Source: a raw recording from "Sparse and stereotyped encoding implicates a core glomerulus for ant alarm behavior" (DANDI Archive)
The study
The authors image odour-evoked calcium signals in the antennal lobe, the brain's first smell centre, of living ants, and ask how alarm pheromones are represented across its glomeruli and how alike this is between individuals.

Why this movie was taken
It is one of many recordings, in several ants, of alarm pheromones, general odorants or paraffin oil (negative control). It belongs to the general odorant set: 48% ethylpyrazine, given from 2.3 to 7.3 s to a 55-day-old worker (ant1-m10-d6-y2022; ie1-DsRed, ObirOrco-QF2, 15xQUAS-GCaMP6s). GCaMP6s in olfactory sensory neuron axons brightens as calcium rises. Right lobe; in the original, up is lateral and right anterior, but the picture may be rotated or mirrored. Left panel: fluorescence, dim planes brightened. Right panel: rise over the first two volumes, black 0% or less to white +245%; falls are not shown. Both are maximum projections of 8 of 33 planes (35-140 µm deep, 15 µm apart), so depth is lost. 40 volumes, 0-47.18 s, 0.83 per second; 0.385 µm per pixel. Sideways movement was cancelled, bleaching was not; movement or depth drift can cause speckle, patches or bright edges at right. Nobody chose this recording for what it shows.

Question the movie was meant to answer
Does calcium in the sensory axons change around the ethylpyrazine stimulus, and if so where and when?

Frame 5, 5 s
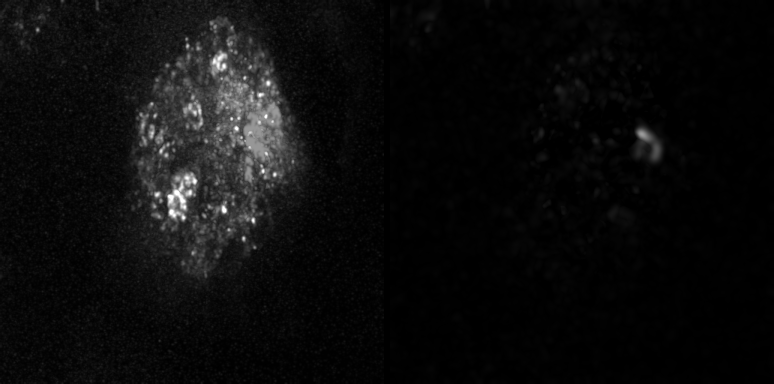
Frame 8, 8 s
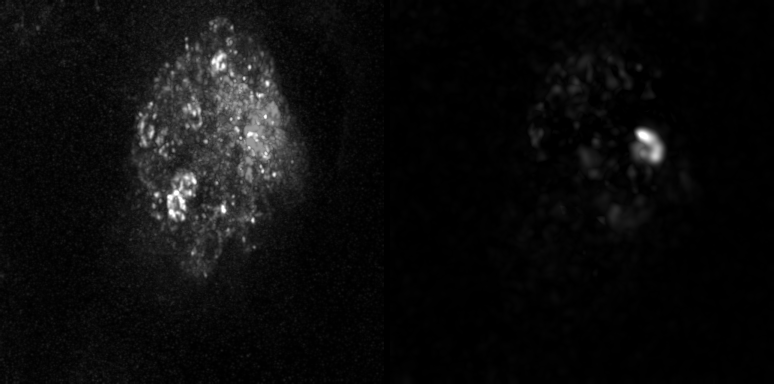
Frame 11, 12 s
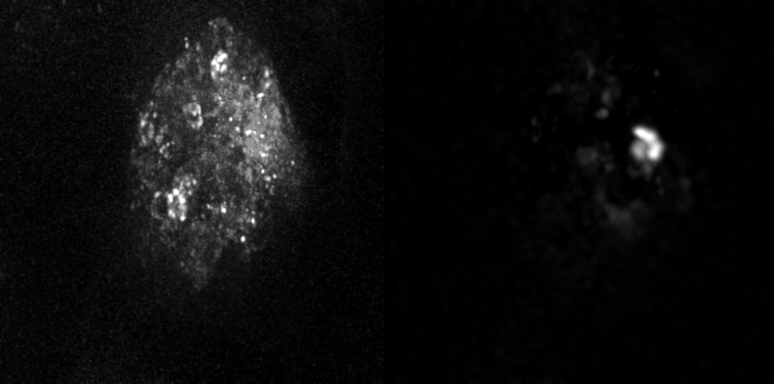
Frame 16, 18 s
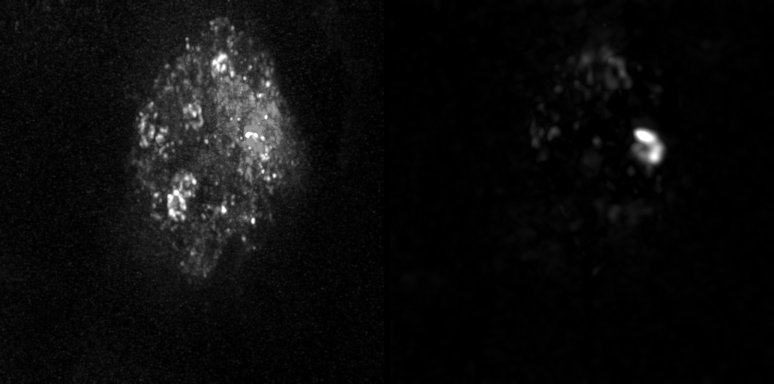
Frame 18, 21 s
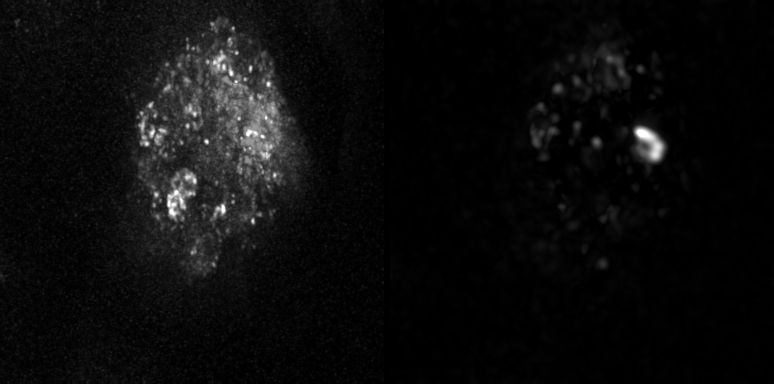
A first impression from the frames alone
Calcium in one set of sensory axons outlasts the odour pulse by almost 40 s. Seen: the site rises between frames 4 and 5 and is still well above baseline at frame 40, when resting clusters again match the start. Its lower arm keeps climbing until about 12 s, after the odour ended at 7.3 s. Known: GCaMP6s normally decays within seconds, so the indicator alone is unlikely to explain this. Inference: lingering concentrated odour, prolonged receptor or Orco firing, or slow presynaptic calcium clearance. The movie cannot separate these. Persistent input would mean prolonged drive onto projection neurons unless presynaptic inhibition or depression intervenes.

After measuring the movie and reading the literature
Ant smell-fibre signal outlasts odour by 40 seconds
After a five-second puff of concentrated ethylpyrazine, the strongest spot in the ant's first smell centre stayed bright for about 40 seconds in 4 of 4 recordings from three ants, whereas most signals to ethanol (one recording) and an alarm odour (one recording) faded; odour lingering near the antenna, which nobody measured here, may be the whole reason.

What cannot be decided comes first: odour at the antenna was not recorded, no paraffin-oil movie or dilution was available, and the source paper could not be opened. The cause and any effect on projection neurons are untested.

What is seen is sound. Sensory axons normally quieten once an odour goes. Here a hook-shaped site near the edge of a clonal raider ant's antennal lobe brightens during a 2.3-7.3 s ethylpyrazine pulse, climbs until about 11 s, stays near threefold brightness past 30 s, and is still 87-135% above baseline at 47 s. The plain fluorescence panel shows it too, and bright tissue dims slightly over the movie. The right panel takes the largest rise over 8 of 33 planes and clips the brightest pixels, so it can exaggerate weak speckle and flatten the plateau, but it could hardly have produced this compact, odour-locked site. Brief dips are mostly movement.

It repeats in 4 of 4 ethylpyrazine movies from three ants: the strongest site keeps 75-113% of its early response at 41-47 s. It is absent at the strongest site in 2 of 2 movies of other odours, one of ethanol in the same ant and one of an alarm pheromone in another; at the aligned position, a small ethanol response is gone by about 30 s.

A wider count changes the reading. Sites keeping at least half their early response number 45 of 78 with ethylpyrazine, 3 of 25 with ethanol and 0 of 7 with the pheromone. Weak sites may be movement speckle, and one ethanol site does persist (0.76). So persistence is not confined to 'one set of axons'; it goes mainly with the odour. That favours something shared by the antenna, namely lingering ethylpyrazine at a 48% dose (about 65%), with the most responsive axons affected longest. Against this, some sites in the main movie fall while the strongest does not, which needs unequal receptor sensitivities that were not shown. Continued receptor firing (15%) and slow clearance or indicator saturation (15%) remain open; the weak ethanol response is not a test of clearance after a large load. The first reader's list of causes was right, as was the warning that the movie cannot separate them; the 'one set' wording was too narrow.

The lab's follow-up, using the same odours, plots time courses only for alarm-sensitive glomeruli that ethylpyrazine did not activate. The nearest paper opened, in moths, attributes earlier sustained responses to odour stuck in tubing yet finds some activity outlasting a cleaner stimulus; fly axons show prolonged responses too. What is left is a repeatable new example of a known, delivery-prone phenomenon.

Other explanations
(1) Receptor or neuron keeps firing after the odour is gone, about 15%. For: odour-dependent and repeatable; such activity is reported in moths even with a cleaner device. Against: many sites share the persistence (45 of 78), which points to something common such as the stimulus. Test needed, cannot be run here: photoionisation trace with spikes.
(2) Slow calcium clearance or indicator saturation after a large load, about 15%, or contributing to either. For: the strongest site persists in every ethylpyrazine movie, and the aligned ethanol control was only 20-30%, so it does not test clearance after a big load. Against: ethylpyrazine sites of 50-100% persist (repeat 88 to 67%, 71 to 60%, 53 to 57%; ant C 71 to 69%) while ethanol 132 to 24% and pheromone 113 to 14% do not; these cross-movie comparisons cover different sites, sometimes different ants.
(3) Movement, depth drift or display artefact for the strongest site, under 3%. For: the projection picks the largest rise over planes, only 8 of 33 planes are seen, and movement is clear. Against: left-panel rise, stable compact shape, odour-locked onset, four movies, absent at the aligned ethanol position. For weak sites (20-60%) drift is a serious rival; ant B moves most.
(4) Delayed network effects on terminals, about 2%; no evidence.

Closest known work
Nearest, opened: PMC11449909, moth receptor neurons: earlier sustained pheromone responses are attributed to odour interacting with the delivery tubing, though with a cleaner device some activity could last more than 15 min. Same: sensory input outlasting odour and the same delivery-or-biology question. Differs: moth, pheromone, spikes.
PMC5960692 (opened): fly receptor-axon calcium; median 27% of responses 'prolonged', but most positive responses returned to baseline within the recording; pulses checked by photoionisation detector, with suction. Differs: fly, lower doses, shorter.
PMC11265976 (opened): same species and method, one slower decline to 3-hexanone. Differs: odour, glomerulus.
PMC9028461 (opened): review citing fly mutants in odour-binding proteins or an esterase with prolonged responses.
What is left as new: only the case, ethylpyrazine in ant sensory axons for about 40 s. Memory-only lead, not found: 'supersustained' fly and ultra-prolonged mosquito receptor responses.

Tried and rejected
My first reading that weaker ethylpyrazine sites recover while the strongest persists: withdrawn as a general statement. It holds for several sites in the main movie, but the repeat has 11 of 25 and ant C 17 of 25 persistent sites, and the main-movie site (214,224), aligned, does not decay in the repeat (about 36% throughout).
Depth drift or baseline artefact as cause at the strongest site: rejected. Duplicate frames: none. Slow decay of every response in the preparation: rejected by ethanol and pheromone movies, one each. Frame 30 and 38 dips as calcium events: rejected, movement. Fitted time constants above about 300 s are not used (poor fits to plateaus). Carry-over between trials: site/tissue baseline 1.64 main, 1.46 repeat, 1.65 ethanol; trial order unknown, no conclusion. Ant B's site is matched by position only, with later onset and heavy movement.

